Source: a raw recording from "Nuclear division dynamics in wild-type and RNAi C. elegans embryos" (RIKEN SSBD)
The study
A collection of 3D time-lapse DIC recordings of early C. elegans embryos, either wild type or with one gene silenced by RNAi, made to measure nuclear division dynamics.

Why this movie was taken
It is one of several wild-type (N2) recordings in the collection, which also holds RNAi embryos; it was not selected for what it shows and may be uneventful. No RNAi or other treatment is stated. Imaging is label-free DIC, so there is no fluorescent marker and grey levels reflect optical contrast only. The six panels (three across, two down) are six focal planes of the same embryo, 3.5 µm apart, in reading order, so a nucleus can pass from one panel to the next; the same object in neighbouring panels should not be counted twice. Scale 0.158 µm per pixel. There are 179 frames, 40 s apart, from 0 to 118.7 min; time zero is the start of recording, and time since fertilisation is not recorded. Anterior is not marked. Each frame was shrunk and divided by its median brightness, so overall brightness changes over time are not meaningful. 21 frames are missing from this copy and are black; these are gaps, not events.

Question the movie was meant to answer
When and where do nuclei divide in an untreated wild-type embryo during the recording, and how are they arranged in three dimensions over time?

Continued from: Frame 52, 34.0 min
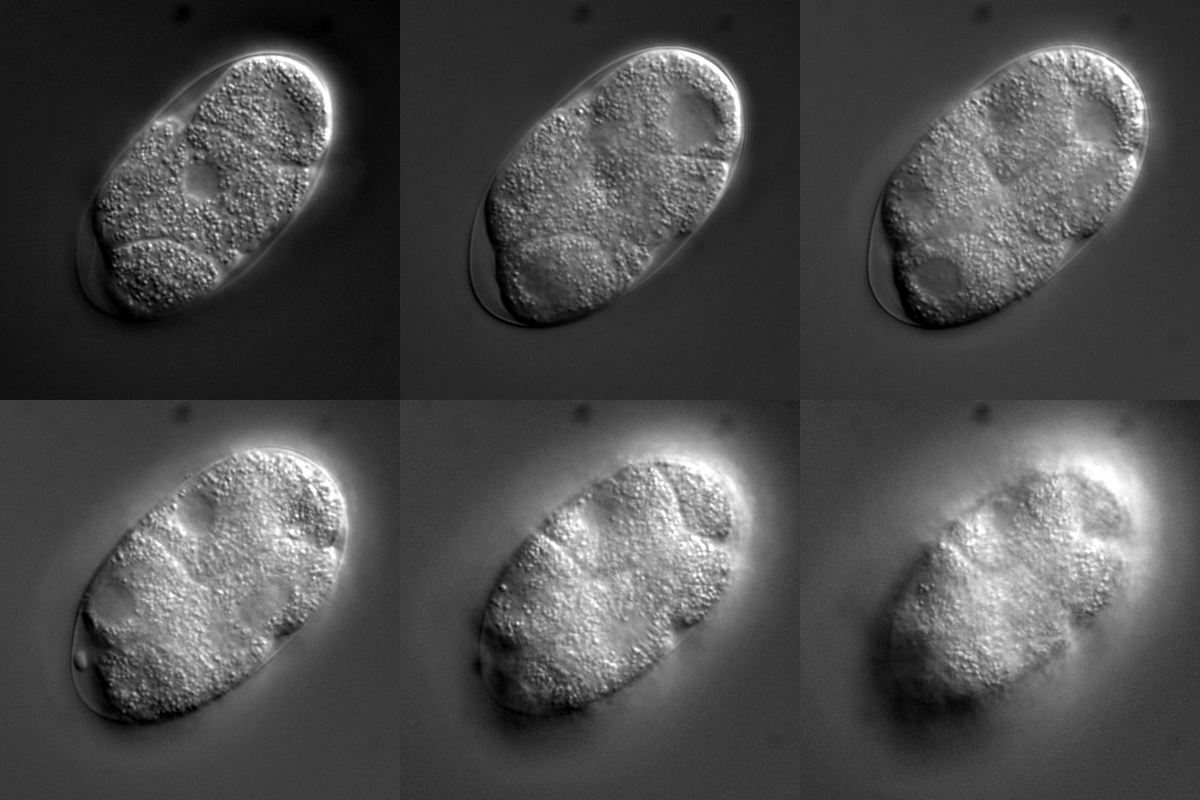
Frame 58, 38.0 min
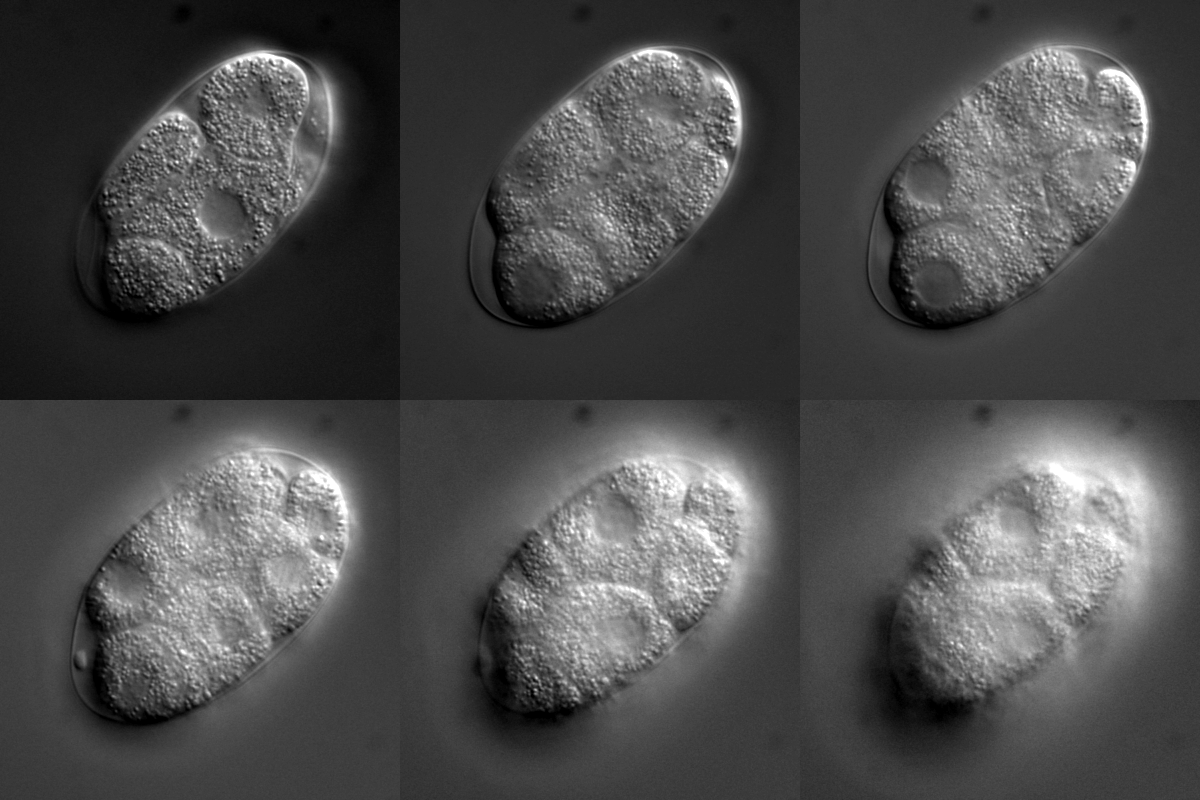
P2 has entered mitosis last and is now cleaving, bringing the embryo to eight cells. Its nuclear outline fades between 34.7 and 36.0 min, about three minutes after EMS's, and a stretched clearing follows. The posterior surface first notches at 36.7 min. P2 rounds away from the posterior shell in the shallowest plane by 37.3 min, and by 38.0 min a deep notch separates a larger dorsal cell, provisionally C, from a smaller posterior-ventral one, P3, lying in deeper planes. The smaller cell lies beside E, as expected if the germline pole has turned toward E; in other embryos, P2 reverses its PAR polarity this way and keeps P granules in P3.

EMS has completed cytokinesis. E's nucleus has re-formed in the third and fourth planes, and MS's in the fourth to sixth, more anterior.

The AB granddaughters are in interphase with enlarged nuclei. ABpl's nucleus shifts ventrally in the shallowest plane, while ABpr's sinks to the fifth and sixth and ABar's rises toward the third. These opposing moves indicate rearrangement, probably from cortical tension and crowding, rather than focus drift alone.

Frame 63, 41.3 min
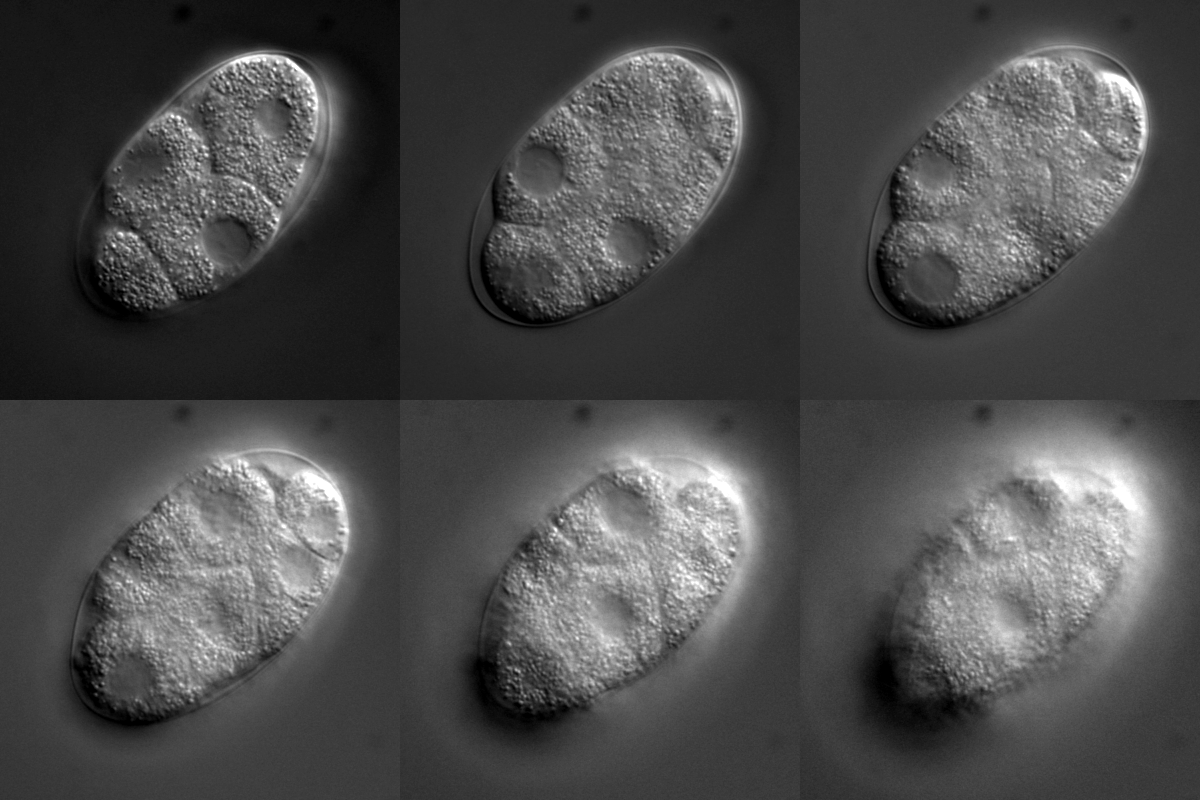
P2 has finished dividing, so the embryo now has eight cells in interphase or, for the four AB cells, possibly nearing prophase. C's nucleus is rounding up in the first plane by 38.7–40.0 min, and P3's becomes visible in the fourth. A thin, sharp border now separates P3 from E, supporting the posterior-ventral P3 and dorsal C identities. All AB outlines remain intact, so their next mitosis has not begun.

Two AB cells keep moving while the midline cells hold still. ABar's nucleus rises by more than one plane, roughly 4.5 µm, and ABpl's moves about 4 µm ventrally and anteriorly across the left face. E and P3 stay within a fraction of a plane of their former depth and MS stays deep, while ABal and ABpr change by less than half a plane. A rigid roll or focus drift should have carried all of them, so this is mainly rearrangement among cells. In other embryos, chiral cortical contractility drives ABpl this way. C spreads against the shell as adhesion probably recovers after cleavage.

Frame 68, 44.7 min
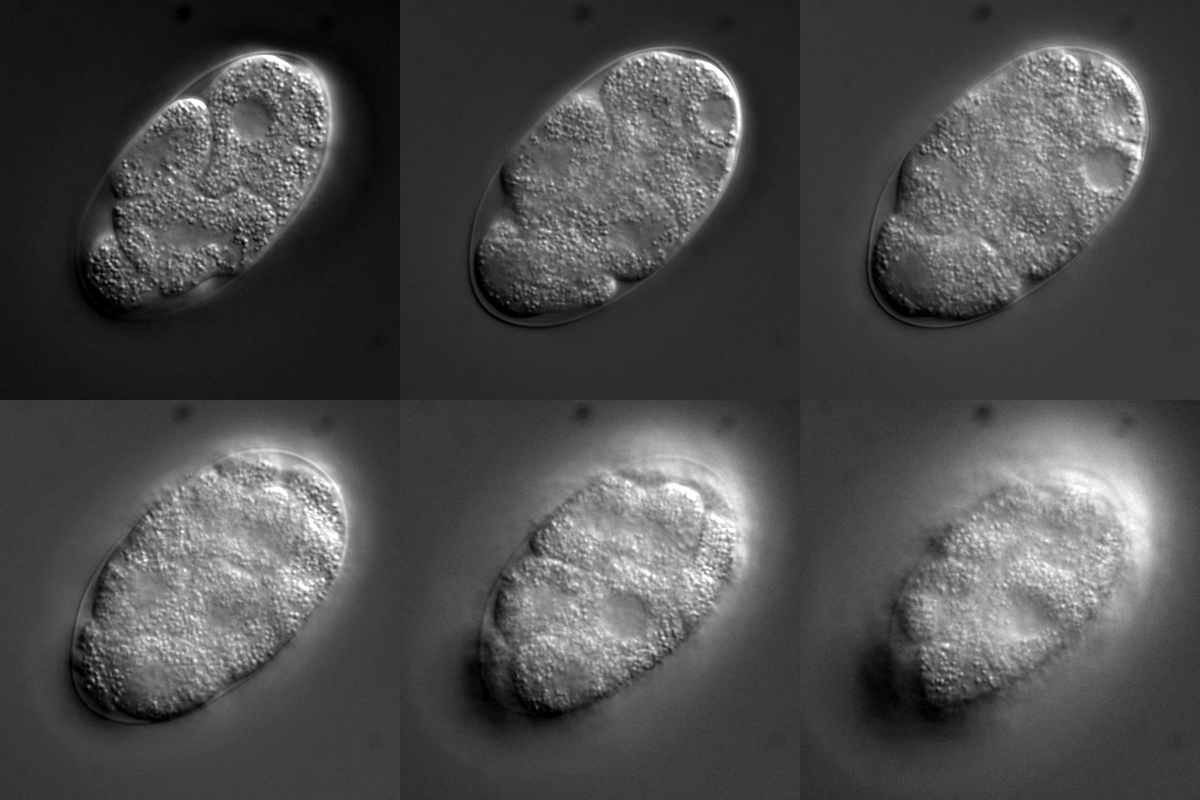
The four AB granddaughters have entered mitosis nearly together, while MS, E, C and P3 remain in interphase or early prophase with intact nuclei. AB outlines blur from about 42.7 min and are gone by 44.0 min, indicating envelope breakdown within roughly a minute or two of each other. By 44.7 min the anterior ABal is stretched across the embryo, ABpl holds an oblong clearing in the first plane and ABpr lengthens in the fifth, probably in metaphase or anaphase. Their surfaces round up and notches deepen between cells as actomyosin tension probably rises. I cannot resolve a definite cytokinetic furrow or whether ABar's spindle differs in axis, as Wnt signalling makes it do in other embryos.

Within about a minute and a half, P3's nucleus rises from the fourth plane to the second and E's from the fourth to the third, a sudden shift of up to about 6 µm, while MS's stays deep. ABpr's posterior end bulges toward the space beneath P3, so AB elongation probably displaces them, perhaps with some roll.

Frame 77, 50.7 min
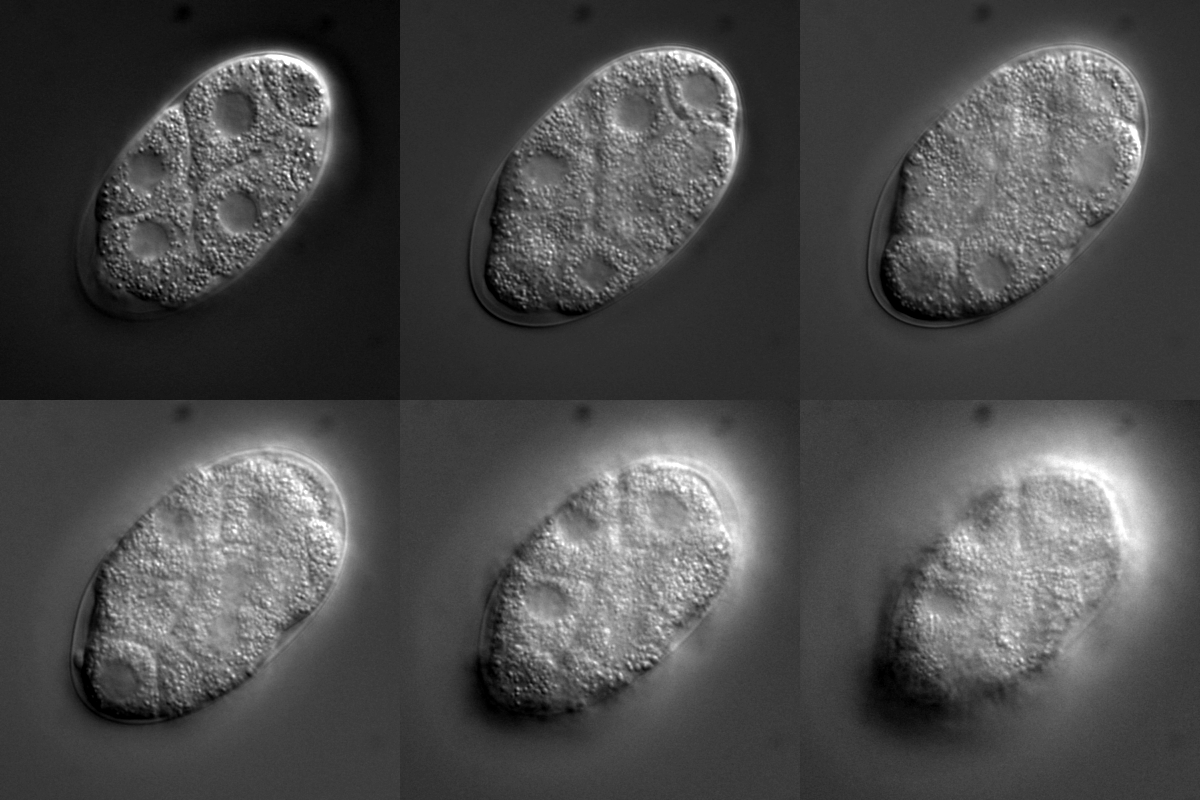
The four AB granddaughters complete mitosis nearly together, bringing the embryo to 12 cells as MS and E appear to enter mitosis. Furrows notch ABal, ABpl and ABpr by 45.3 min, so these cleave within about 40 s of one another. Faint daughter nuclei appear at 46–47 min, and all eight AB nuclei are distinct by 50.7 min, enlarging as chromatin probably decondenses.

Their positions now suggest the division axes. ABal's daughters (second to fourth planes), ABpl's (first) and ABpr's (fifth) lie along nearly parallel lines, whereas ABar's probable daughters lie in the first and fifth planes, roughly perpendicular. In other embryos, ABar's spindle rotates 90° under Frizzled/MOM-5 and CED-10/Rac control (PMC2814829), with Wnt coming partly from C.

MS and E have round nuclei until about 49.3 min. MS's is no longer distinct from about 50.0 min and E's is blurred at 50.7 min, probably at envelope breakdown. C and P3 keep intact nuclei. P3's now reaches the first plane, probably through crowding or roll.

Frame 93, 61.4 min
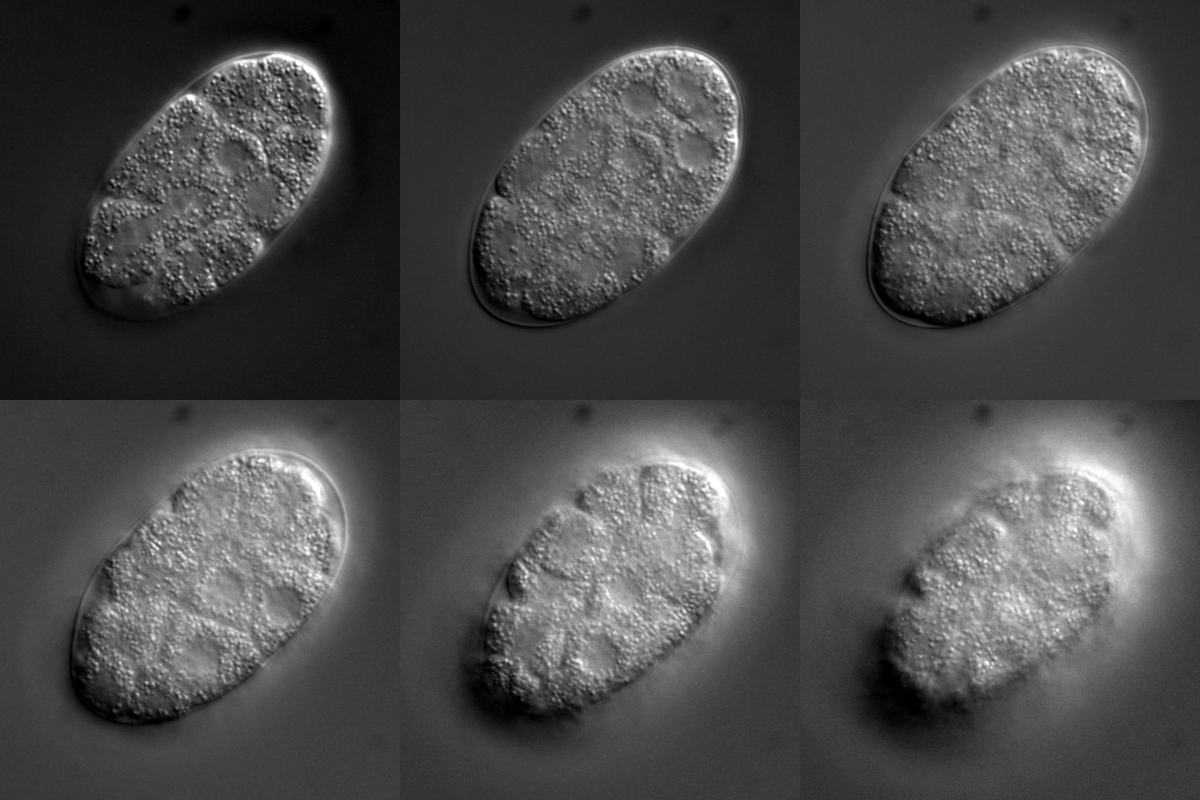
The embryo finishes the MS and E divisions, C divides after them, and the eight AB cells then enter their next mitosis nearly together. MS and E round up and cleave at about 52–54 min, with deep ventral notches marking their tense surfaces. Their daughters' small nuclei are clear by 56.0 min. E's posterior daughter, Ep, lies shallow beside P3 and its anterior daughter, Ea, against the ventral surface in the fourth plane; MS's daughters lie ahead of them. C's nucleus loses its outline at about 55.3 min, a spindle-like clearing follows, and a new border cuts its dorsal territory at 57.3 min, bringing the embryo to 15 cells.

The AB nuclei stay large and intact through 58.7 min but lose their outlines between 60.0 and 60.7 min. An anterior cell on the left face then holds a stretched clearing, probably a spindle, and deeper dorsal cells round apart. AB's interval between mitotic entries is about 17 min and C's, counted from P2's, 19–20 min, so the lineages keep drifting out of step. P3's nucleus fades at 61.4 min, about six minutes after C's, so it is probably entering mitosis. I see no E-cell ingression yet.

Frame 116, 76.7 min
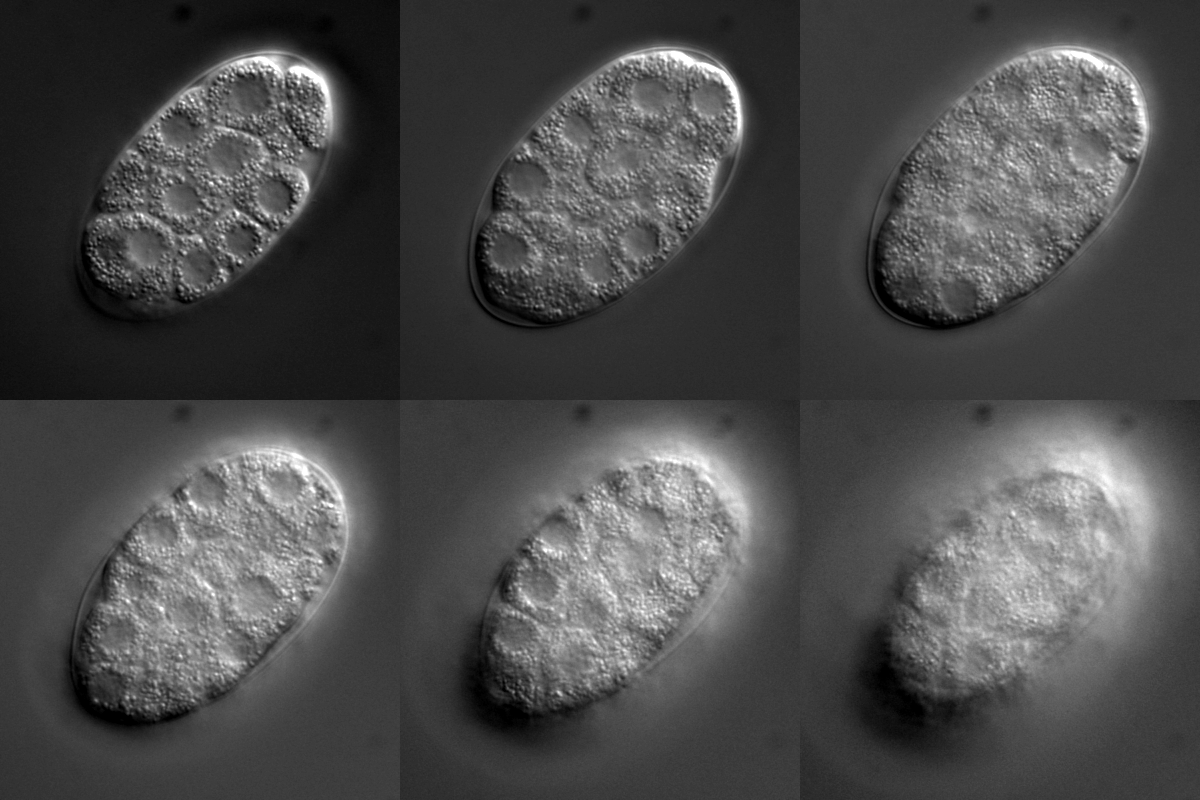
The embryo completes the 8-to-16 AB division, P3 divides, and MS's daughters divide before the AB cells' next round. AB furrows cut at about 61–62 min and small round nuclei re-form from 62.7 min. A posterior cleft at 62.7–63.3 min splits P3, and by 64.7 min its daughters show two nuclei: probably D, shallower, and P4, ventral and beside Ep. MS's two daughters lose their nuclei at 69–71 min and round up with sharp borders at 72.0 min. Following these lineages gives 26 cells: 16 AB, four MS, two E, two C, D and P4, although I can count only about 20 distinct nuclei at once. The AB nuclei remain intact 16 min after their last mitotic entry.

Ea and Ep keep large nuclei and do not divide. Both hold their distance from the ventral surface from 62 to 72 min, then begin moving inward; by 76.7 min Ea's nucleus has moved almost 3 µm and Ep's about 1 µm. This is probably the start of gastrulation: in other embryos it begins at the 26-cell stage, when these two cells internalise by apical myosin constriction (PMC10081768).

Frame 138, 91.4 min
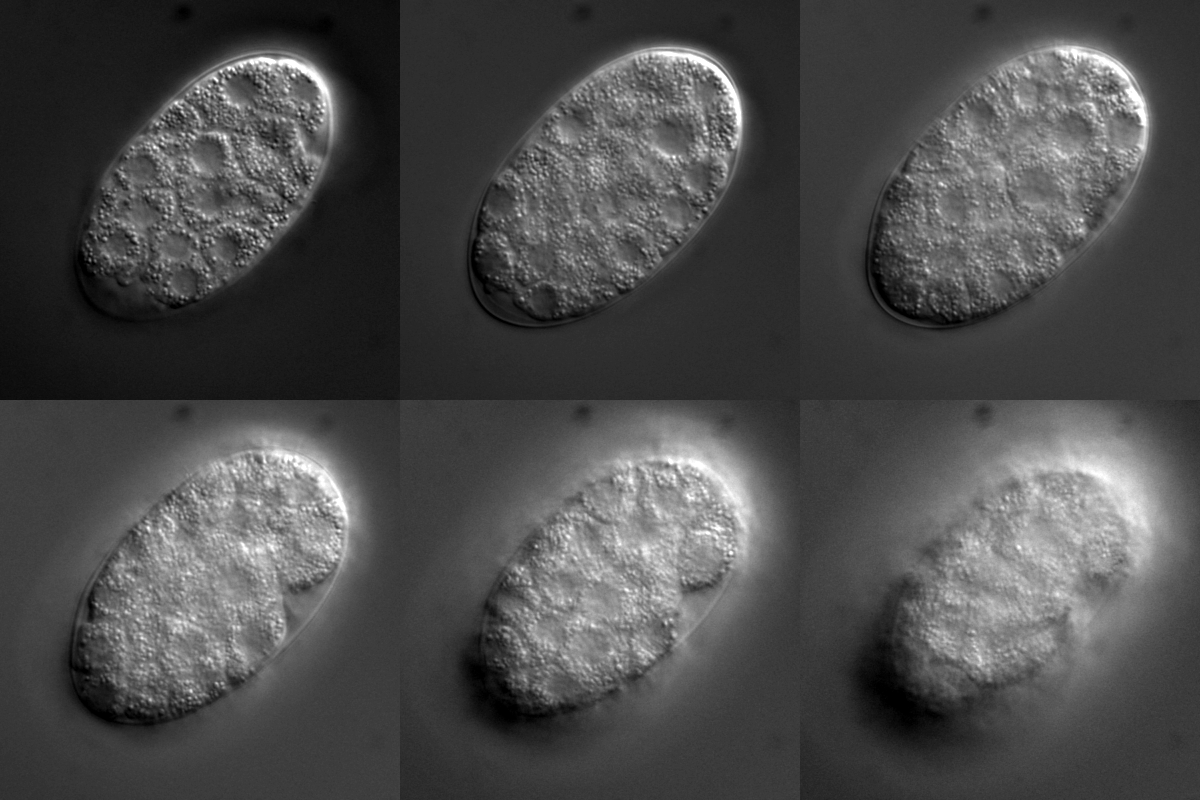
The two E cells sink inward while the AB cells go through the 16-to-32 mitosis around them. By 91.4 min Ea's nucleus lies about 6 µm, and Ep's about 4.5 µm, farther from the ventral surface than at 72 min. Most AB nuclei on the left face that I could follow stayed within about 1 µm in that direction up to 83 min, so whole-embryo roll cannot explain most of it. Both E nuclei stay large and intact while AB nuclei vanish, as expected if their cycle is lengthened; E's daughters are the first cells to gain a gap phase in other embryos (PMC4309120).

C's two daughters lose their nuclei at 78.7–79.3 min and a furrow shows at 80.7 min. Most AB nuclei are intact through 82.7 min, fade from about 83–85 min and are gone by 86.7 min, with small nuclei re-formed by 88.7–91.4 min. AB's cycle thus took about 24 min, against 17 before.

A ventral notch appears in the fourth and fifth planes at about 80 min and becomes a sharp cleft by 91.4 min. The rounded, granular cell behind it is probably P4, followed from P3's division; its nucleus sinks a plane and shifts about 4 µm anteriorly, with no sign of mitosis.

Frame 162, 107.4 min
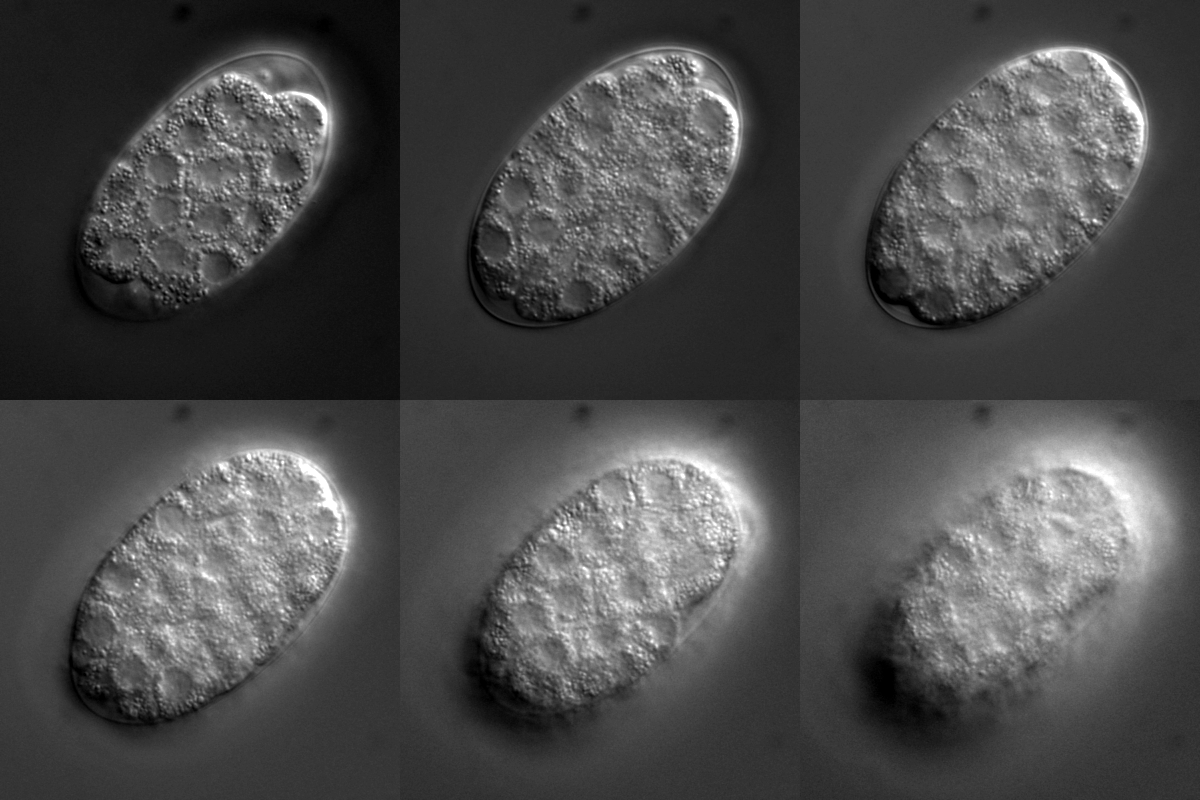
The embryo closes most of its ventral cleft over the ingressed E cells while the AB cells stay in interphase, which fits the sealing phase of gastrulation. Ea's and Ep's nuclei lose their outlines inside the embryo at about 93–95 min, some 43 min after E's own mitotic entry. They therefore probably divide only once inside, as normally internalised E cells do.

The cleft is widest around 94 min, where the rounded posterior cell, probably P4, bulges into it. Its nucleus moves about 5 µm anteriorly along the ventral side between 91 and 96 min, staying intact. The cleft narrows by 99.4 min and is only a shallow notch in the fifth plane by 107.4 min. In other embryos, MS cells and then AB cells, P4 and a D daughter extend over the endoderm and seal it in a rosette, the later cells starting after the AB mitosis (PMC3583717); P4's timing here fits.

The AB nuclei remain round and grow clearer across the left face, with no shared loss of outlines. About 22 min after the last AB mitotic entry, this cycle is already nearly as long as the previous one.

From about 96 min the left posterior surface draws back from the shell, leaving by 107.4 min a smooth, rounded cell with an intact nucleus beside a deep notch. Cortical tension probably rounds this cell, but its lineage is unresolved.

